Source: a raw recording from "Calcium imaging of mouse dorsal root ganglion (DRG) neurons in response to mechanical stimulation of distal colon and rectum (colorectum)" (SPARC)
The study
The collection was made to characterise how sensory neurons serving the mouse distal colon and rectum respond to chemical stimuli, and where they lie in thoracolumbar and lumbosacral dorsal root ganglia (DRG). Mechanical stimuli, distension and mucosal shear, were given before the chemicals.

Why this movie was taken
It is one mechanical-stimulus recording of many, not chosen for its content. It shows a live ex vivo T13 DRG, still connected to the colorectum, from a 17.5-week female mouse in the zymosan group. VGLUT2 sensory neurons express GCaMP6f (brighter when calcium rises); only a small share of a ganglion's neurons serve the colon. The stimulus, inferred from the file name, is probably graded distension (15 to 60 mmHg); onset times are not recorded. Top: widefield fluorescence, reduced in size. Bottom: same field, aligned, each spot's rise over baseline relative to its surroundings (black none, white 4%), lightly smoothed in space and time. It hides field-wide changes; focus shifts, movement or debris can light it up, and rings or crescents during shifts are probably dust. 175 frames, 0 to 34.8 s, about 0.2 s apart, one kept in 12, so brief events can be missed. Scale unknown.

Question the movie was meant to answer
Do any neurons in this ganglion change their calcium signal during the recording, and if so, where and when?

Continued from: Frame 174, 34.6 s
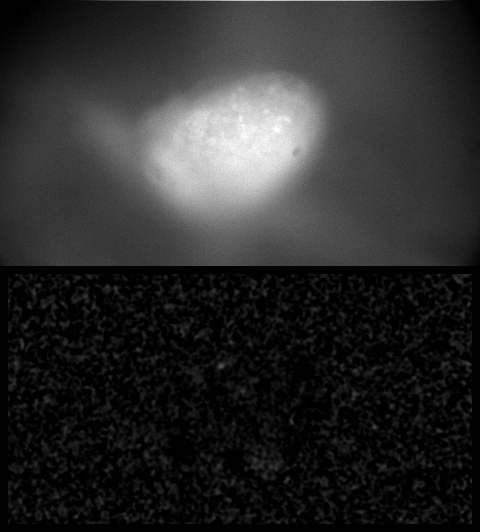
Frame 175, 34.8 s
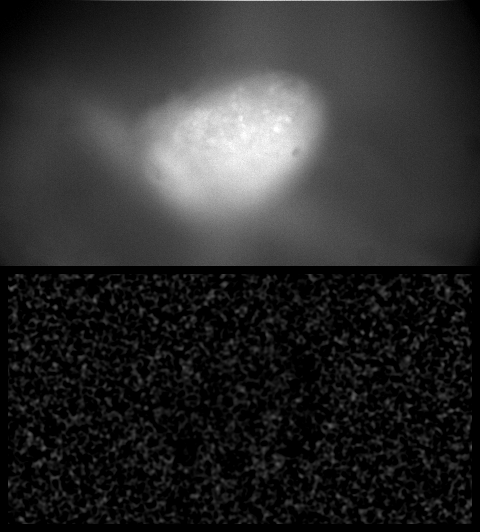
No neuron convincingly changes its calcium at the very end. The small neuron near the ganglion's edge is no longer distinct at 34.8 s, 0.2 s after it was clearest. GCaMP6f in a sensory soma would normally take longer to release its calcium, but the speckle has also grown, even outside the ganglion, probably because the last frame has less temporal smoothing. The spot's loss is therefore not evidence that it stopped firing, nor that the flicker was false; it leaves a weak signal unconfirmed. The fleck's crescent disappears in the same interval, which fits the slight shift relaxing.

The lower-margin haze looks broken into patches, but its average brightness is unchanged, so whatever raised it at about 32.4 s is still present. It could be a deep, defocused neuron and remains unassigned.

The recording ends with its best evidence in the staggered transients of single cells: the deeper neuron's rise and clearance around 19 to 23 s, the mid-ganglion neuron's repeated events between about 10 and 22 s, and the edge neuron's paired bouts near 28 to 30 s. Whether distension or spontaneous firing drove them remains open.

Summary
In a DRG, each sensory neuron carries spikes from the periphery past its soma toward the spinal cord. Spikes opening voltage-gated calcium channels would brighten GCaMP6f, which then fades as calcium is cleared, within 1 to 2 s in similar DRG recordings [PMC6513768].

Three spots start raised: two broad discs at the blurred lower margin and a weaker one opposite the nerve, which drifts steadily down throughout. The lower pair fades in turn, at about 5.4 to 7.2 s and 7.2 to 10 s. The one farther from the nerve rises again by 10.8 s and 15.8 s, its neighbour at 16.4 s, and both are near their lowest level from about 20 s. A compact mid-ganglion source fires repeatedly, at 9.8, 11.4, 13.2, 15.2 and 17.0 s, then faster to 19.6 s, with further events at 21.4 and 27.8 s. A displacement lasting about half a second disturbs the view at 14.0 to 14.4 s. The strongest transient, in a cell set deeper into the ganglion, begins at 18.6 s, surges at 20.0 to 20.4 s and nears baseline by 23.4 s. Two neighbouring nerve-side cells are active at 17 to 20 s, one of them again at 31 to 32 s, and an edge cell has two bouts at 28.8 and 30.2 s.

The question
Yes, several individual neurons very probably change their calcium. The best cases are the deeper cell (18.6 to 23.4 s), the mid-ganglion cell (repeatedly, 9.8 to 21.4 s and 27.8 s), the edge cell (28.2 to 30.8 s, with weak flickers before and after) and the nerve-side pair. The edge site also brightens strongly, by about 8 to 9%, in the mucosal-shear recording of the same field, and the mid-ganglion site weakly, which supports real cells. The lower pair clearly changes, but no somata are resolved there. Whole discs brighten and dim in place; most of their fall precedes the drift correction, whose strip at the frame's upper edge grows only from about 14 s, and moving dust gave bright and dark pairs instead. Defocused neurons are therefore likelier than dust. The haze at the lower margin from 32.4 s is unassigned. The movie shows no synchronous response, cannot link any change to distension, and cannot identify colonic neurons.

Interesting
1. The mid-ganglion cell's events come mostly 1.6 to 2 s apart and shorten to about 1 s as its calcium climbs. This could be ongoing rhythmic discharge, perhaps altered by zymosan, or a response to a stimulus. Staggered activity is not special to zymosan: a saline-group ganglion under distension also shows it. Confidence is high for the repetition, low for the cause. Longer unstimulated recordings from treated and control ganglia, then lidocaine on the nerve, which silenced peripherally generated firing in an inflamed-paw model [PMC11017743], would test it.

2. Both lower-margin sites look darker than their surroundings at 34.8 s. Each spent the first part of the recording raised, and the panel's zero lies near a spot's middle level, so the dark end may simply be their true rest and the bright start ongoing firing. Confidence is moderate. A recording that begins before any stimulus, with a calcium-insensitive red reference, would separate this from focus drift.

3. The deeper source surges before its first rise clears, as renewed firing would make it. Its disc is evenly bright, so it gives no evidence about GCaMP6f in the nucleus. Confidence is high for the transient. The full frame rate, five images for every 0.1 s or so, with simultaneous electrophysiology, would show how many spikes lie beneath it.

